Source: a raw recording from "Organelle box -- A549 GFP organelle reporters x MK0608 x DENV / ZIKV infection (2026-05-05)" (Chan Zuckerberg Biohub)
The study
Live human A549 lung adenocarcinoma cells, each well carrying one GFP organelle marker and one mCherry virus reporter, are filmed with MK-0608 (an inhibitor of viral genome replication) or its solvent DMSO, with or without dengue (DENV) or Zika (ZIKV) virus.

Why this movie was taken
It is one field of well D3, uninfected and given 30 µM MK-0608; fields of DMSO well D2 are the vehicle comparison. Top left: GFP-tagged G3BP1, a stress granule marker. Top right: label-free phase, one plane. Bottom left: mCherry pAL40, a DENV infection sensor; from general knowledge, such sensors are anchored in the endoplasmic reticulum and enter the nucleus once cut by viral protease. Bottom right: merge, GFP green, mCherry magenta. Spinning-disk confocal, 0.353 µm per pixel; four frames at 0, 6, 12 and 18 h after the first frame. The time since drug addition is not given. GFP is a maximum projection that may miss part of the cell depth; fluorescence is shown at gamma 0.7 and can saturate. Bleaching, drift and focus are uncorrected; cells may move, divide or detach unseen between frames. Fields of one well may overlap and are not independent replicates.

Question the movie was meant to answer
Over 18 h without virus but with MK-0608, how do G3BP1 distribution, the sensor signal and the cells look, and does anything change?

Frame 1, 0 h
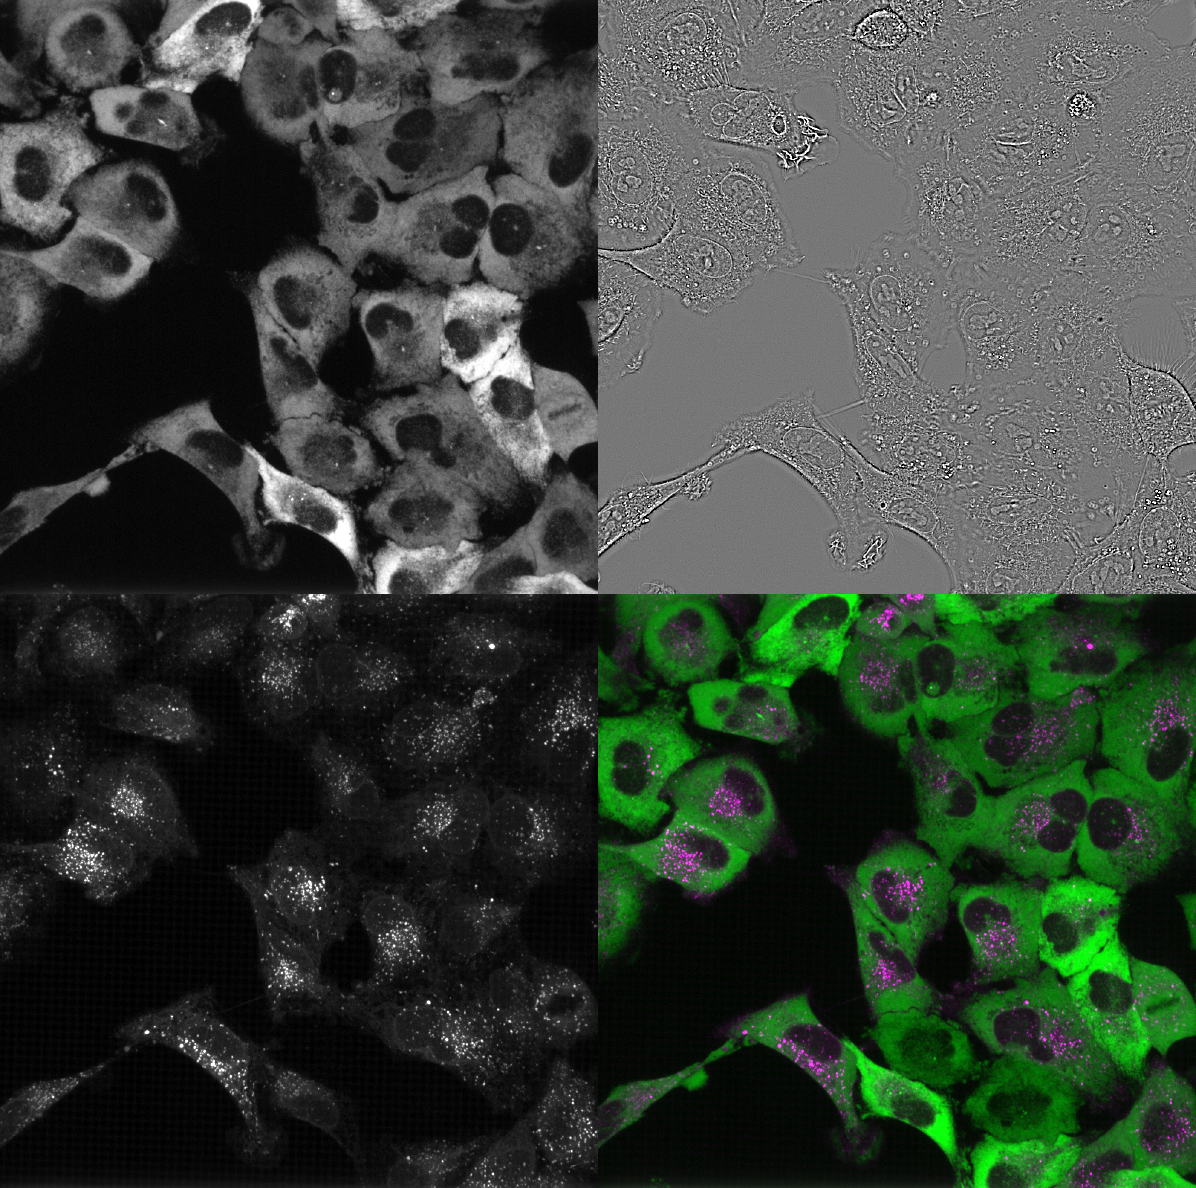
G3BP1 is mostly dispersed in these cells, as expected without widespread stress. It is a cytoplasmic RNA-binding protein; when stress blocks translation initiation, mRNAs run off ribosomes and G3BP1 condenses with them into stress granules. Here it fills the cytoplasm evenly and is largely kept out of the nuclei, with only small bright specks in some cells, which could be tiny granules or aggregates of tagged protein. Expression varies severalfold between neighbours.

The sensor looks largely uncut: mCherry forms a faint ER-like haze, traces the nuclear rims and collects in many puncta beside the nucleus, with no strong nuclear accumulation. The nuclei are not empty, though. They carry a weak haze close to that of the cytoplasm around them, from ER above and below or a little free mCherry. Two neighbouring cells low in the sheet lack haze and puncta alike, so both signals come from the reporter rather than autofluorescence, and these two could not report infection. The puncta are probably lysosomes, where acid-stable mCherry persists after the reporter is degraded, though nothing here marks them.

The cells are an unevenly spread, subconfluent sheet, several with lobed or paired nuclei. One near the right edge is in metaphase: its chromosomes exclude G3BP1 as a narrow bar, and the protein fills the rest of the cell because the nuclear envelope has broken down. At least this cell has entered mitosis with drug present.

MK-0608 is a nucleoside analogue that, once phosphorylated, stops viral RNA polymerases. With no virus, the next 18 h test for host effects and reporter background; a drug effect needs the DMSO well.

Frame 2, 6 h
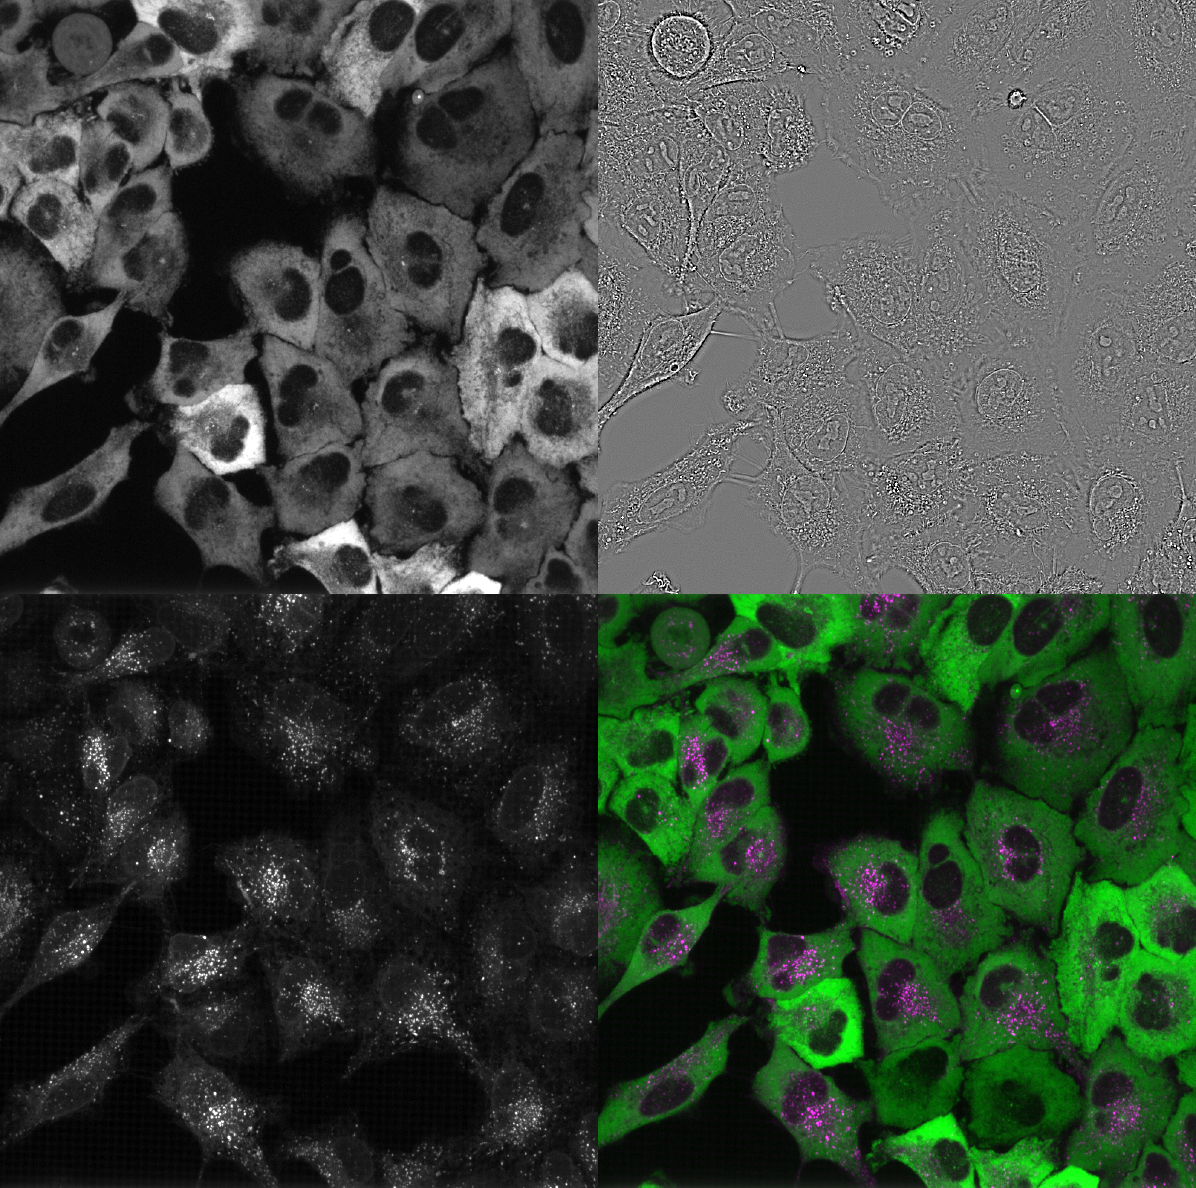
The cells keep migrating and cycling with the drug present, and G3BP1 stays dispersed, so six hours have brought no sign of a translation-arrest stress response. The few small specks have not become the many large cytoplasmic granules expected of such a response.

The cells have rearranged so much that many cannot be matched across the gap, but the pair without sensor is still side by side near its earlier place, so crawling and spreading explain the partly filled open area better than drift of the field. Cell-free area has fallen from about 30% to 17%. The metaphase cell cannot be followed, so its outcome is unknown. A different cell, at the upper left, has rounded up and is probably in mitosis: G3BP1 fills it except for a faint central patch, and the sensor puncta ring that patch, as they ringed the metaphase plate at 0 h. This fits condensed chromosomes without an envelope, perhaps a plate seen face-on, and the smooth, unblebbed outline argues against death. Two small, compact neighbours below it could be recent daughters, but no division was seen.

The sensor still forms juxtanuclear puncta and nuclear rims. The weak haze over nuclei has not grown, so it is probably background, from overlying ER or a little free mCherry, rather than progressive cleavage, as expected without viral protease.

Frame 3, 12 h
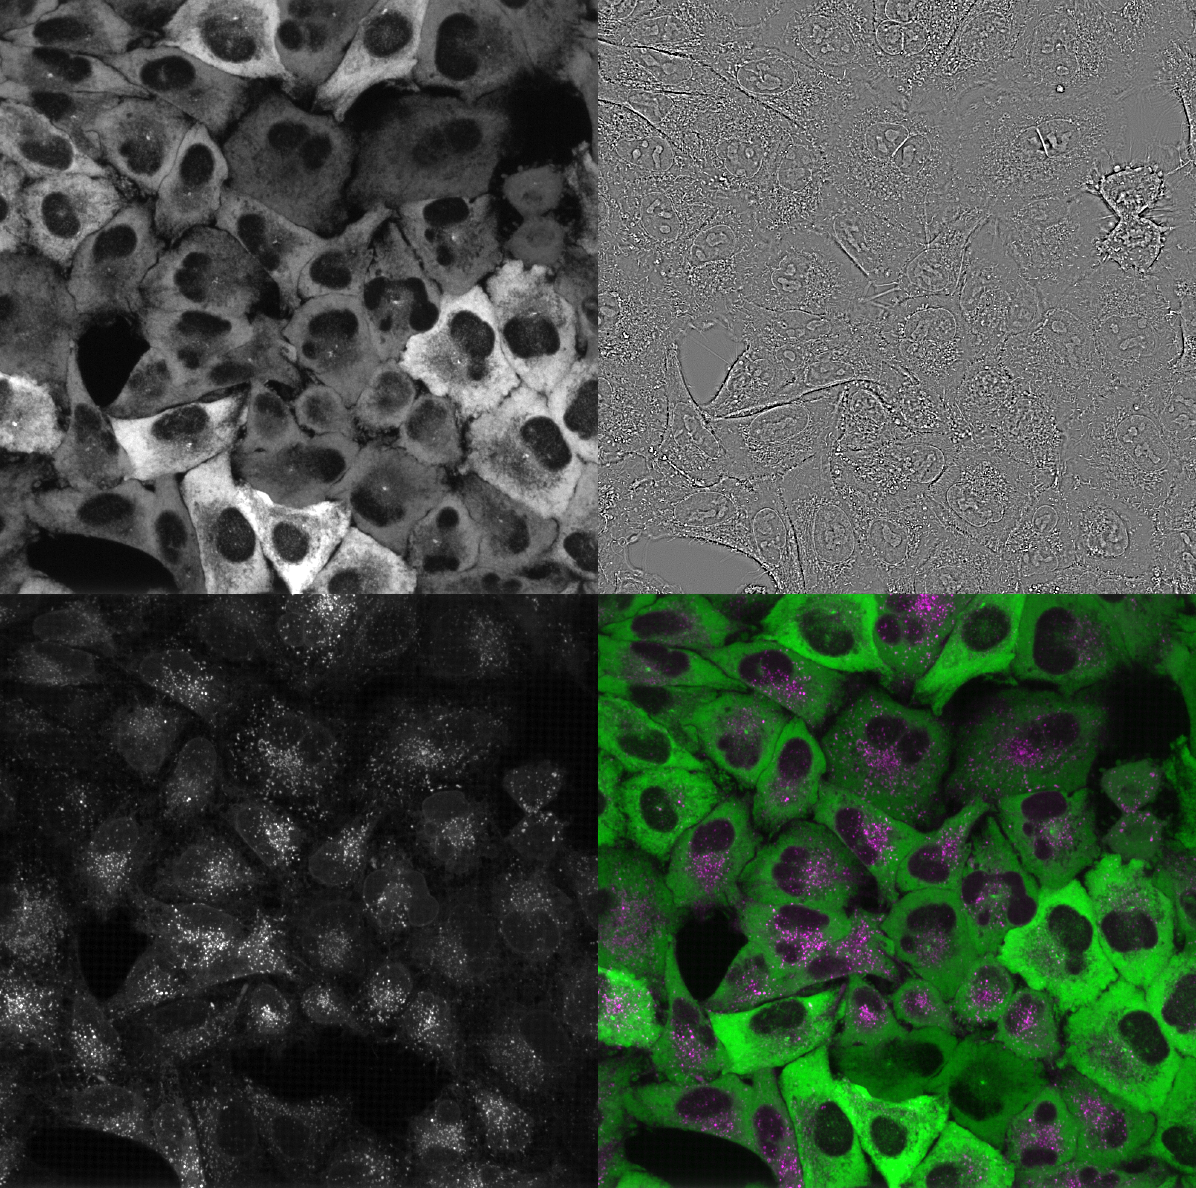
The cells are still dividing and spreading in the drug. At the right edge, an hourglass-shaped pair is in cytokinesis: G3BP1 fills both halves around a dim chromosome mass in each, sensor puncta gather on both sides of the narrow neck, and the outer margins bleb, as dividing cells often do. So at least one cell has progressed through anaphase with MK-0608 present. A patch beside the pair that cells covered at 6 h is now bare, perhaps because the mother or its neighbours pulled in. Four small, compact cells near the lower centre may be recent daughters, though their births fell between frames.

Cells now fill most of the central gap, and the cell-free area has dropped to about 7%. Two large, dim neighbours with multiple nuclei stay recognisable above it and have moved only about 10 µm, so migration and probably proliferation, more than drift, explain the closure.

G3BP1 remains dispersed, with just one or a few juxtanuclear specks in many cells, unlike scattered stress granules. The sensor faintly outlines several nuclei and still lies over them as a weak haze, much as at the start, so nothing suggests that cut reporter is building up there. The two adjacent cells without sensor persist at the lower centre.

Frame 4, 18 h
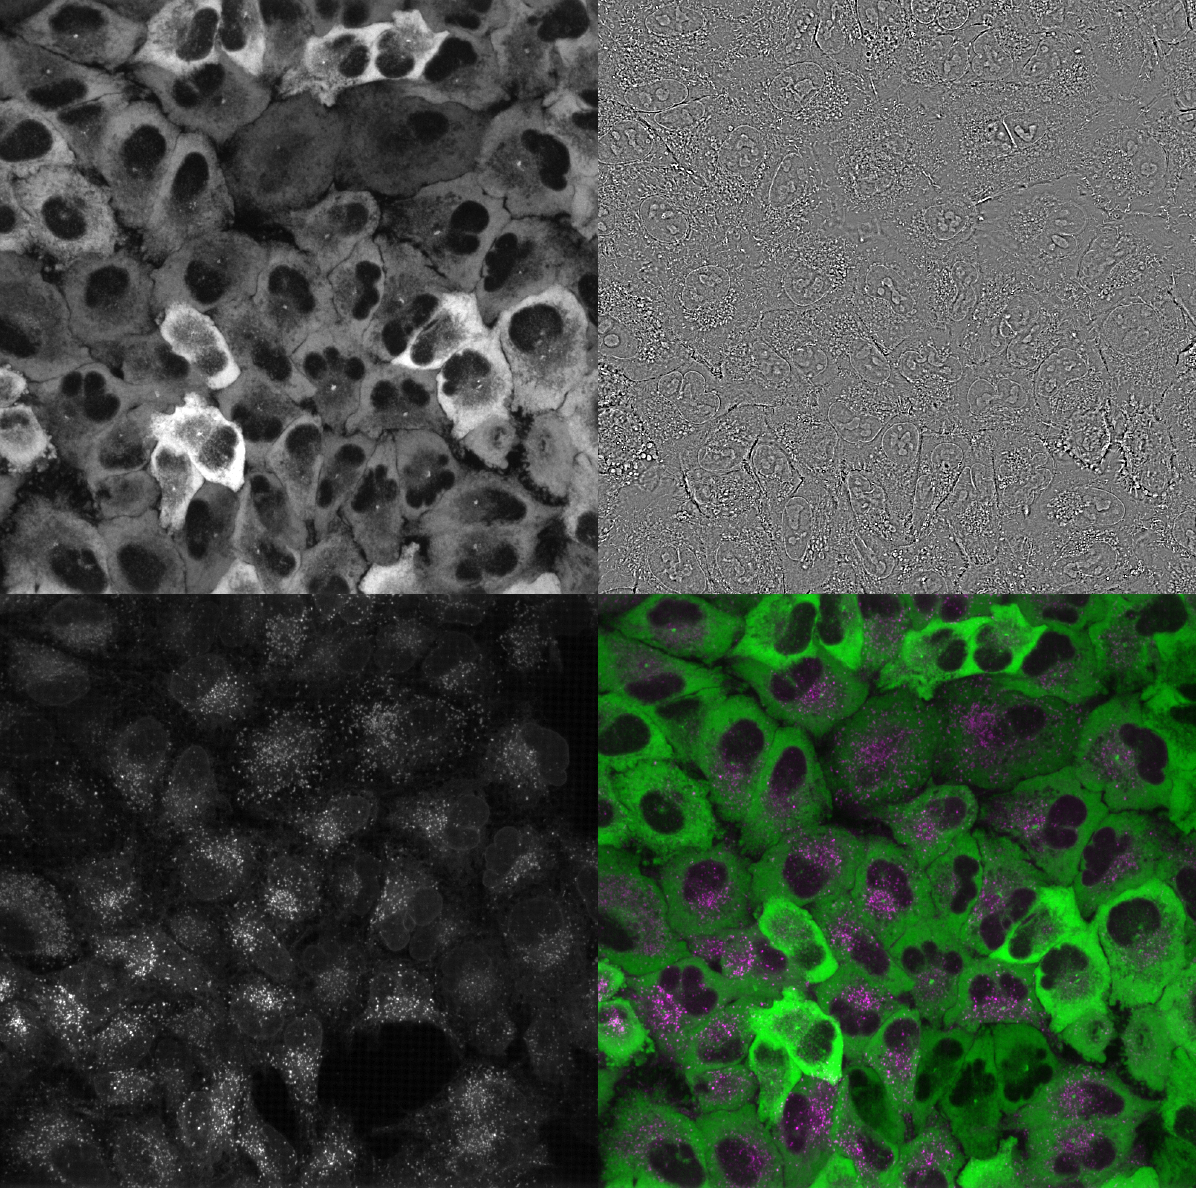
The cells have grown into a nearly confluent sheet, with only about 1% of the field left bare, so drug exposure has not stopped migration or proliferation, though only DMSO can show whether it slows them. The gaps open at 12 h have closed and many cells are more tightly packed. At the lower right, two rounded neighbours with ragged margins and small, indistinct nuclear areas are probably sisters finishing mitosis; their sensor puncta gather on the sides that face each other, as in the cytokinetic pair at 12 h. About four cells now lack sensor where two did before, three touching and a fourth set apart by a thin sensor-bearing neighbour, as expected if both divided and passed on the defect, though immigration is possible.

G3BP1 remains dispersed, so there is no sign of a widespread stress granule response at any sampled time. Its specks, often single and seated in the hollow of a lobed nucleus, could be aggregates near the centrosome. Lobed or multiple nuclei are common but predate this interval.

One large dim cell has nearly lost its nuclear gaps: G3BP1 over its nuclei has risen from under half to about three quarters of the level in its cytoplasm, and its nuclear outlines, sharp in phase at 12 h, are no longer clear although its neighbour's are. Mitotic entry or overlying cytoplasm could explain this. The sensor still rims the nuclei and covers them with the same weak haze as before, without accumulating strongly inside, giving a low but not zero uninfected background.

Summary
G3BP1 patrols the cytoplasm of these A549 cells and would condense with untranslated mRNA into granules if stress blocked translation initiation. The sensor should stay in the ER until viral protease releases it to the nucleus; a related ER-anchored reporter did this in dengue-infected but not mock-infected cells (PMC9640912). Without virus, neither switch was visibly thrown at 0, 6, 12 or 18 h: G3BP1 stayed dispersed apart from small specks, and the sensor traced nuclear rims, formed juxtanuclear puncta, probably lysosomal, and left only a weak, steady haze over nuclei.

The population itself changed. At 0 h the cells formed a gapped sheet, about 30% bare, with one metaphase cell. At 6 h they had rearranged and another cell had rounded up, probably in mitosis. At 12 h one pair was in cytokinesis and the central gap had largely filled. By 18 h the sheet was nearly confluent, about 1% bare, with smaller, tightly packed cells and a probable late-mitotic sister pair. Crawling and division together probably closed the gaps; immigration cannot be excluded, but landmark cells argue against large drift.

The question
G3BP1 distribution and sensor localisation do not visibly change; crowding does. All four frames show dispersed G3BP1 without widespread stress granules and sensor without strong nuclear accumulation. Mitotic or dividing cells at 0 and 12 h, with likely ones at 6 and 18 h, show that cells still cycle in the drug, and no wave of death is evident.

Three DMSO fields look alike: dispersed G3BP1 with similar specks, sensor rims and the same weak nuclear haze, mitotic cells, and bare area falling from 30–43% to 1–5%. Two more drug fields went from 32–43% to 4–5%. So no large effect of MK-0608 shows, but with one well each and overlapping fields possible, a modest slowing could be missed. Brief granules could form and dissolve between frames, and small differences in sensor brightness are unreliable with bleaching and focus uncorrected.

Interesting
1. Sensor-poor cells persist as a cluster: a neighbouring pair at 0, 6 and 12 h, about four cells at 18 h, three of them touching. They lack both haze and puncta, so those signals are reporter, not autofluorescence. They may be a clone that silenced or lost the reporter, and would be missed as infected; similar patches occur in other fields, DMSO included. Moderately sure; test by lineage tracking at 10–15 min intervals and by sorting and genotyping.

2. Many nuclei are lobed or multiple, and at 18 h some lobes ring a G3BP1 speck. Lobes may form around the centrosome, or follow faulty mitosis. They were present at 0 h and are also common in DMSO, so they do not need the drug. The shapes are certain, their cause is not. Test by staining pericentrin, lamin and DNA, with untagged parental cells.

3. A large cell with multiple nuclei at 12 h has nearly lost its nuclear gaps by 18 h while staying flat, and its nuclear outlines are no longer clear in phase. It may be entering mitosis, leaking through a ruptured envelope, or have cytoplasm over its nuclei. Low confidence; test with a DNA dye, a nuclear import reporter and z-stacks.

